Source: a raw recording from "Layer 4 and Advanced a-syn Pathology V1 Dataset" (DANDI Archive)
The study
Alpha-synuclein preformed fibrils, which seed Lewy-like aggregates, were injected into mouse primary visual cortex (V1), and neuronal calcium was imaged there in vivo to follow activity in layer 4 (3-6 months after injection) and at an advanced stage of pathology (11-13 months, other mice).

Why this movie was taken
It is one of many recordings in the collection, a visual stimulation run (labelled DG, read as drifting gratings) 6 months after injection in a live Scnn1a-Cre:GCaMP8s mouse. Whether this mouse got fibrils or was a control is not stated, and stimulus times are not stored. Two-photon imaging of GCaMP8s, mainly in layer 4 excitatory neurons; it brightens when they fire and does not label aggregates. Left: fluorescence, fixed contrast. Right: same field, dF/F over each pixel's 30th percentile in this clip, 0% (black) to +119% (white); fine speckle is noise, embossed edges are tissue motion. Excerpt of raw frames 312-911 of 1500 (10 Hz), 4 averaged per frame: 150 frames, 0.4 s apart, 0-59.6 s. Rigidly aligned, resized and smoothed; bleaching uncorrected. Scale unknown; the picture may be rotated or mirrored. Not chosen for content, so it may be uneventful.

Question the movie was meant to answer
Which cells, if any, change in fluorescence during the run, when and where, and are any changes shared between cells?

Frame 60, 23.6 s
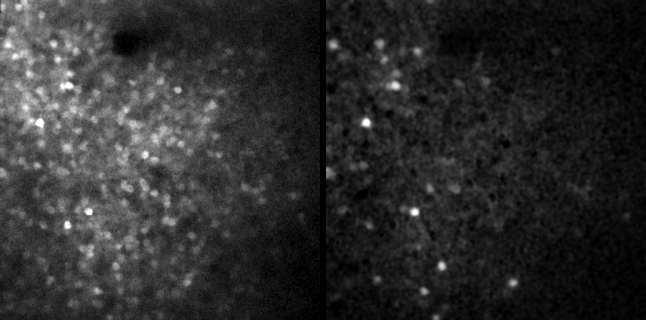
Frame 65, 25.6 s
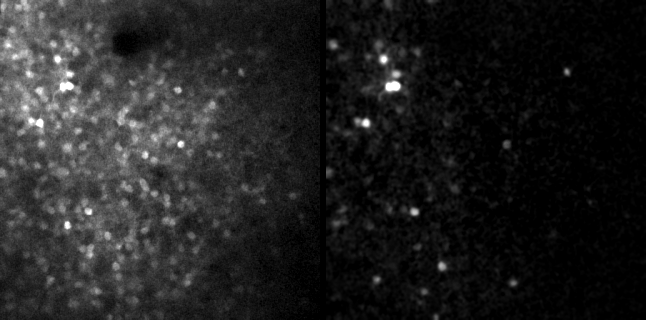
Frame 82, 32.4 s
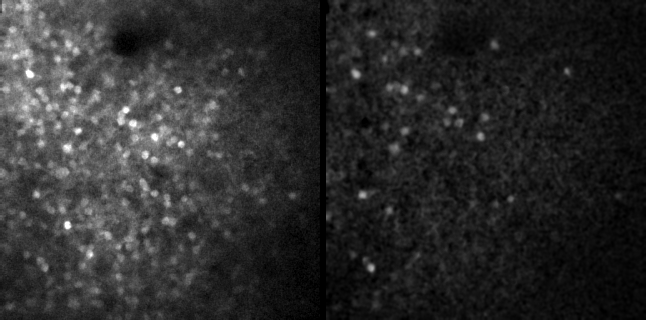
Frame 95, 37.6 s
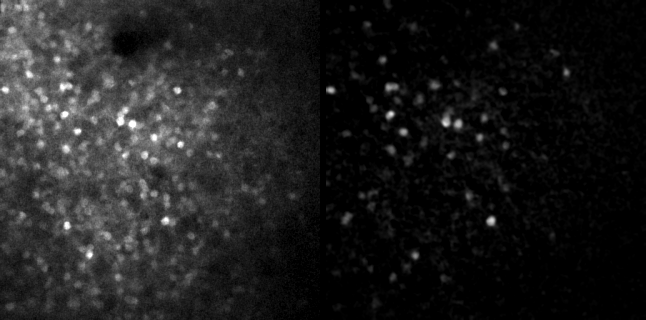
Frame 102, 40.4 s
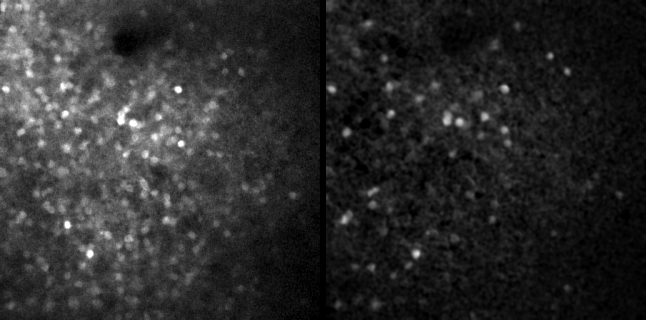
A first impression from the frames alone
One local group of neurons is re-used with different members dominant each time. Matching positions across close-ups suggests that the flank events at 22-28, 33-36 and 45-52 s use the same few cells. At 25.2-25.6 s the pair and the left-edge-side neuron are strong and the cell above the pair is weak. At 34.0 s the pair returns with that weak upper neighbour and another cell above, but the left-edge-side neuron is missing. At 45.6-48.0 s the left-edge-side neuron and the upper neighbour dominate and only a weak pair member joins. This is neither an all-or-none ensemble nor independent firing: the rank order appears to change within a fixed group. Inference: members may share input or recurrent connections but prefer different stimuli, so a sequence of orientations would reorder them. The notes did not identify these as the same cells.

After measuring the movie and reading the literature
Same few neurons relight in changing combinations
In one minute of mouse visual cortex imaging, the same four nearby neurons lit up again in different combinations, but the switching is no more than independently firing cells would show, so it does not point to one special local group.

What is seen holds up. In this one movie, 4 of 4 named neurons are the same cells across the three events: residual movement is at most 0.4 px, and single-cell centroids repeat within about a pixel when active. Their combination changes. At 25 s all four are bright. At 33-36 s the pair is near 1.0 dF/F, the upper neighbour 0.36, and the edge-side cell silent (-0.09). At 45.6-48 s the edge-side cell (1.10) and upper neighbour (0.91) lead, with the pair at 0.19-0.35. The last two patterns survive six analysis settings. A trough separates the weak pair member from its bright neighbour, so it is not blur. Averaging, alignment and excerpting could not create this, but display clipping makes the exact order at 25 s unreadable. A fourth episode at 56-58 s lights all four again.

The meaning is much weaker. The decisive test, whether combinations follow grating orientation, cannot be run because stimulus times are not stored. The available substitute failed: whole-field brightness has a 4 s rhythm in 3 of 4 movies, a plausible stimulus clock, but the 28 rises of these four cells do not follow it (p 0.46), and population rises follow it in only 2 of 4 movies. Running or arousal therefore remains possible.

Nor do the cells form one clear local group. They split into the pair with the cell further up (r 0.85-0.91), and the upper neighbour with the edge-side cell (0.76), whose other partners lie up to 157 px away. The four do correlate beyond independent timing (0.47, p 0.0017) and beyond most flank quads (top 1.3% of 4,095), but they were chosen for being co-active and 55 quads match them. None of the three overlaps between the events the reader named is significant; three involving the later fourth episode are. Cells on at 25 s do not reliably correlate later (p 0.07, or 0.04 with one pair member dropped). Above all, changing leaders proves nothing: the rate exceeds independent firing in 0 of 4 movies, and shifting these four traces independently gives it 99% of the time.

The best reading is ordinary cells with partly overlapping activity, about 65%; stimulus preference as its cause is inferred, not shown. Ensembles with shared members (PMC8376248) and mixed tuning with weak local clustering, including in layer 4, are published. Nothing is left as new, and nothing here bears on synuclein pathology.

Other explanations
1. A dedicated local ensemble with flexible membership (recurrent or shared input), about 12%. For: r 0.47 is in the top 1.3% of 4,095 matched flank quads and above the shift null (p 0.0017); 3 of 6 event-pair overlaps exceed chance (A/D 0.02, B/D 0.02, C/D 0.003), all involving event D. Against: picked after the fact; 55 quads do as well; among the three events the reader named, 0 of 3 overlaps are significant (A/B 0.07, A/C 0.14, B/C 0.46); the forward test from 24.8-26 s to 31-60 s gives r 0.124 v 0.017, p 0.07 in the flank and 0.08 field-wide (0.04 if one pair member is dropped). More general window-reuse z scores are over 2 in 2 of 10 windows here, but in 6 of 9, 5 of 10 and 4 of 10 windows in the other movies (late windows overlap their test period, so are inflated). Some reuse is therefore likely, but not specific to this group.
2. State- or movement-linked activity (running, arousal), about 20%. Not testable, no behaviour data. For: long U/E plateau, and no 4 s locking of the four cells.
3. Artefact (drift, bleed, bleaching, clipping), about 3% for the membership change. Against: shift at most 0.4 px; E absent in B while others are strong; P1 and P2 diverge at 38-44 s. Clipping does invalidate the order within A.
4. Fibril pathology: cannot be judged; treatment is not stored.

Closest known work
Nearest opened: PMC8376248 (passages read): V1 ensembles in awake mice; about 50% of neurons belong to one stable ensemble, under 20% to more than one. Same: cells recurring in groups, some shared between groups. Differs: layer 2/3, many sessions, defined stimulus. Left as new here: nothing beyond one layer 4 example, not separable from independent firing by its switching.

PMC4974656 (passages read): tuning similarity in mouse V1 falls with distance (about 38 um), weak clustering. Differs: tuning measured; this movie's scale is unknown.

PMC5078743 (passages read): salt-and-pepper orientation in layers 2/3-5 with weak minicolumn clustering, significant in layer 4. Anaesthetised, tuning measured.

PMC8643497 (passages read): striatal fibrils, S1 layer 2/3; pair correlations raised only during whisking. Differs in area, layer, question.

PMC11785254 (passages read): cortical hyperexcitability after fibrils; no matching observation in those passages.

PMC11015011, PMC10774145 (search abstracts only, not opened): V1 onsembles/offsembles; recurrent effects on similarly tuned neighbours.

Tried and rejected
- The left panel for ranking: E's plateau (about 0.6) coincides with the display clip (F0 441, ceiling about 720). The right panel was used.
- A first group statistic (r 0.55, top 0.35%) counted the merged pair twice. Redone in a check: 0.47, top 1.3%.
- My earlier use of the leader-switching rate (35-46%) as support: dropped as positive evidence. A check shows it does not differ from independent firing, so it only shows the motif is uninformative.
- A 5 s onset cadence seen by eye: block-shuffle p 0.57.
- An 11-12 s spacing of the group's rises: four points, no significant peak; not claimed.
- 4 s locking of the four cells: tested, negative (p 0.46).
- Tracking the cells to 3 months: field registers, cells do not match.

